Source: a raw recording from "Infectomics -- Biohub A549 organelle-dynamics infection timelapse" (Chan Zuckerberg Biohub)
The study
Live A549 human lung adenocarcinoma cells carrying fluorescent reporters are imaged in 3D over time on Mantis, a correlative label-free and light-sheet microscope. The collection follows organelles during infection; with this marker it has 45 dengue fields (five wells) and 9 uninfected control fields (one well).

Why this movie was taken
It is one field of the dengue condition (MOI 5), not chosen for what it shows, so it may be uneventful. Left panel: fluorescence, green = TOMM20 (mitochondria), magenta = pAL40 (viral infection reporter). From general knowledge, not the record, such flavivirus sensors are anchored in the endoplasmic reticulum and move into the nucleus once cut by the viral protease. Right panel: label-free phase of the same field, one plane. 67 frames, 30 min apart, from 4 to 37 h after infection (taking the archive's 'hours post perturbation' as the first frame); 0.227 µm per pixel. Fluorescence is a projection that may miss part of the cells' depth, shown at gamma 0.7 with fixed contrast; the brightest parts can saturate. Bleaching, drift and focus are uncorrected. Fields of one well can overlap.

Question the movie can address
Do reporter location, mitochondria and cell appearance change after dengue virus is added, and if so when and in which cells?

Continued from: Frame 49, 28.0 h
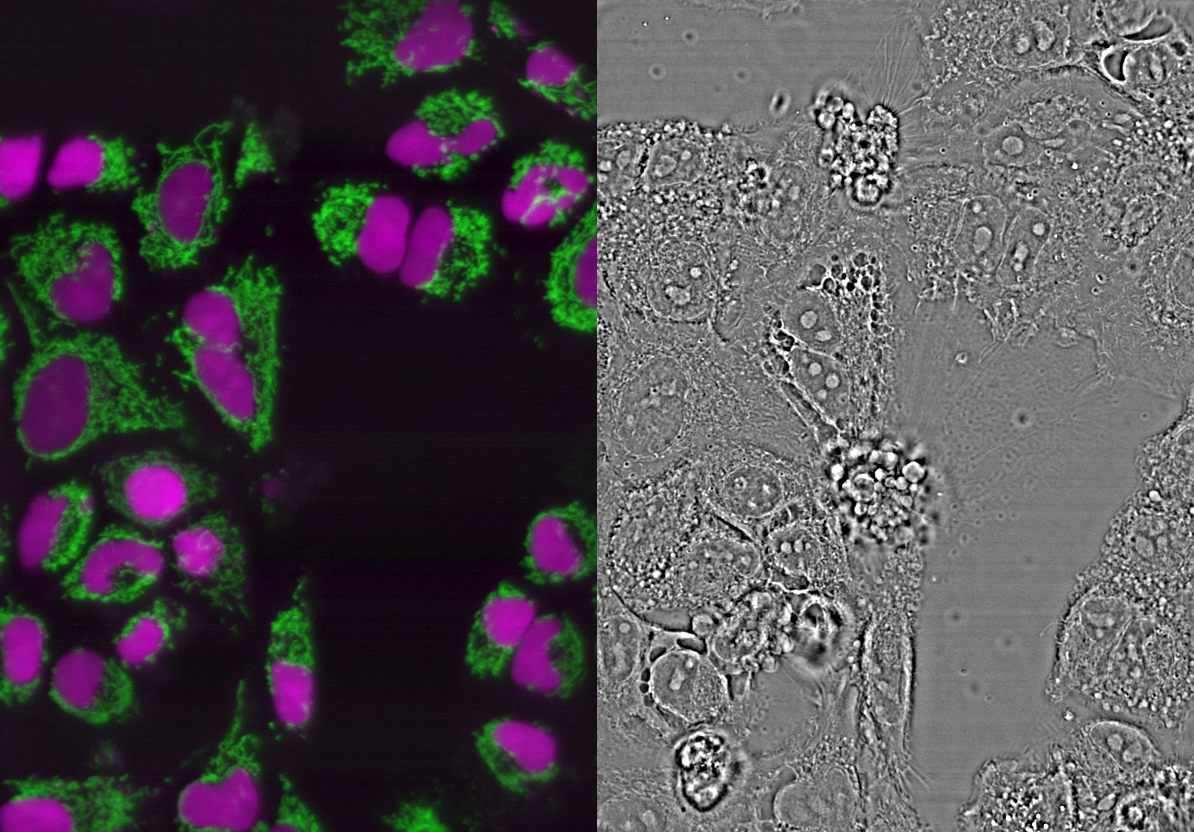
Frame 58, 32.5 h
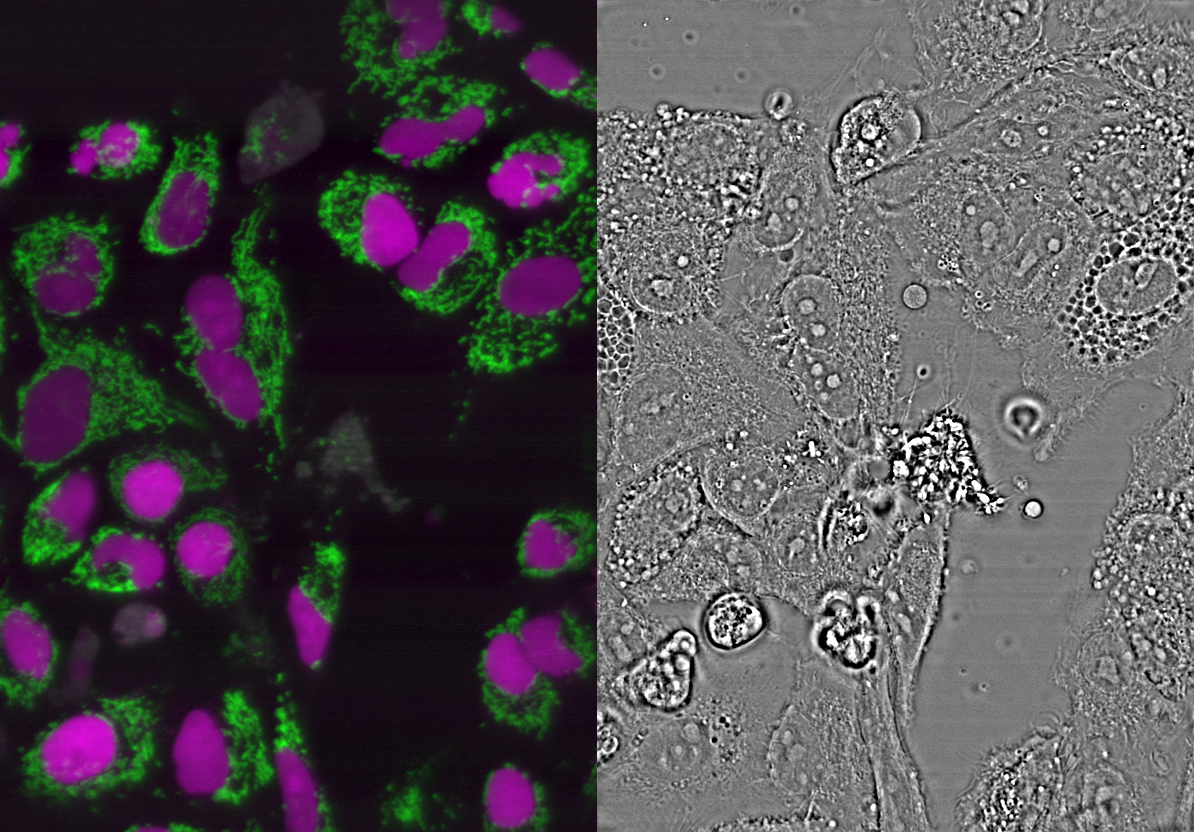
Death continues in the lower island while earlier corpses break down. The cell blebbing there at 28.0 h loses most fluorescence by 28.5 h, and by 31.0 h it is a round body with a small reporter clump. Its vesicle-rimmed neighbour keeps a reporter-filled nucleus and mitochondria until 30.5 h, then becomes a blebbed mass by 31.0 h. The lost puncta-bearing cell condenses into a granular remnant. The upper corpse loses its blebs and swells, with both markers reduced to faint haze, probably secondary necrosis after membrane rupture.

Survivors use the space: a reporter-filled cell moves in from the lower-left edge, while older debris is displaced. The second division's binucleate cell sheds its marginal vesicles and respreads, so its stress was reversible.

A right-edge cell, increasingly in view, has its nucleus ringed by large vacuoles or droplets, with short mitochondria scattered among them. Swollen ER or endosomes, or stored lipid, could explain this; infection alone need not. An upper-left nucleus becomes lobed, possibly early damage. No clear mitosis appears here, whereas uninfected fields still have dividing cells at this age. Most other networks remain filamentous.

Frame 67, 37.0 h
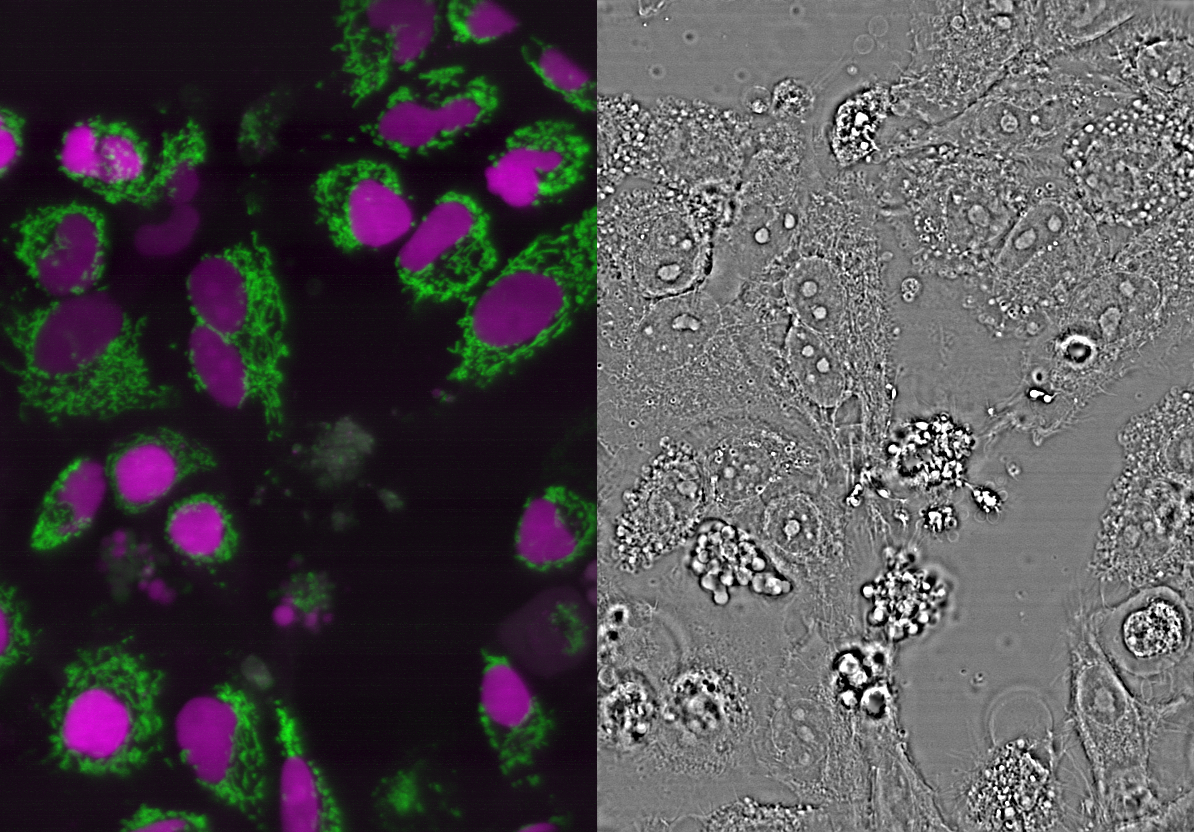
Death resumes in the lower island. The cell with the indented nucleus keeps filamentous mitochondria until 35.5 h, then collapses into blebs by 36.0 h, and the narrow spread cell follows by 36.5 h. Reporter now sits in separate globules within both remnants, suggesting apoptotic nuclear fragmentation, with no obvious mitochondrial warning.

A lower-right cell probably dies another way. From 34.0 h its nuclear reporter leaks evenly through the rounding cell, and by 37.0 h a clear rim has widened around a condensed granular core while the reporter fades. Its mitochondria stay clumped on one side instead of scattering as in the mitoses here, so nuclear leakage with necrosis-like swelling is likelier than mitotic arrest.

The right-edge cell loses its large vacuoles between 33 and 35 h and keeps a filled nucleus and filamentous network, so they were reversible. In the upper-left island, a smooth reporter-filled lobe emerges from one nucleus by 34.0 h and lies clear of its mitochondria by 37.0 h, perhaps by nuclear herniation or migration.

Overall, reporter filled most nuclei between about 7.5 and 18 h, followed by scattered deaths without shared mitochondrial remodelling. Uninfected fields show neither the filling nor the blebbed corpses, so dengue is the likeliest cause of both.

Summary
These A549 cells probably made the reporter on ER membranes, from which a soluble part was released and imported into nuclei. At 4.0 h most nuclei were darker than their cytoplasm. Diffuse nuclear reporter became evident from about 7.5 h, spread through dividing and non-dividing cells by 9–12 h, and filled nearly all nuclei by 16–18 h. Repeated mitoses tested the pool: after about 13 h, nuclear reporter dispersed as cells rounded and refilled daughter nuclei within about an hour, so it was mobile. One division, at 8 h, probably ended with its daughters rejoining as a binucleate cell. Mitochondria scattered in mitosis, then regathered beside new nuclei; survivors' networks were still largely filamentous at 37.0 h. A cell partly out of view probably died by 11.5 h. Clear deaths began around 19 h with a cell whose nucleus never filled strongly. From 21.5 h they included reporter-filled cells, most collapsing into blebs within about an hour, with clusters at 28 h and 36–37 h; one near the end swelled instead.

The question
Largely answered. Reporter location clearly changes: compare 4.0 h (nuclei dark), 9.0 h (nuclei filling) and 16.0 h (nearly all filled, except the granular lower-left cell). In cells ringed by mitochondria, nuclear signal rose from about half the cytoplasmic level at 4 h to about equal at 7–8 h and more than double by 11.5 h. Two dengue fields from other wells fill similarly. Three uninfected fields do not: most nuclei stay at or below their cytoplasm through 37 h, even after division. The onset matches a similar ER-anchored reporter, which enters nuclei from about 8 h after dengue infection [PMC9640912]. NS2B-NS3 cleavage is therefore the likeliest cause, although protease activity was not measured directly and the three uninfected fields share one well. Mitochondria show no shared infection-like remodelling; their coverage of the nuclear rim does not change steadily between 10.5 and 37 h, and fine changes could be missed in projection. Cell appearance changes mainly through deaths, prominent by 23.5 and 37.0 h. Uninfected fields show only small debris late on, so light exposure alone does not explain these deaths. Still, filled nuclei do not predict when a cell dies, and many filled cells survive.

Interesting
1. Nucleoli look large and often irregular at 4–9 h, but many survivors have small, round ones at 37.0 h. This could mean reduced ribosomal RNA synthesis, but uninfected nuclei at 35–37 h also include compact, round nucleoli, so culture age may contribute. Low confidence in a viral cause. Test: nucleolin or fibrillarin staining and nascent-RNA labelling, with matched uninfected cells.

2. Divisions recur until about 26.5 h, then no clear one completes, while three uninfected fields still contain several dividing cells between 31 and 37 h. Infection probably slows or stops the cycle. Moderate confidence, since this is one infected field against one control well. Test: count mitoses across all fields, with a cell-cycle reporter.

3. An upper-right cell, traced as a daughter of the 15–16 h division, lost nuclear reporter at 19.5 h and regained it by 20.0 h without rounding. Transient rupture of its indented nucleus is plausible. Moderate confidence in the event, low in any viral cause. Test: image a cGAS or BAF rupture marker with an independent nuclear-import reporter, at shorter intervals, in infected and uninfected cells.

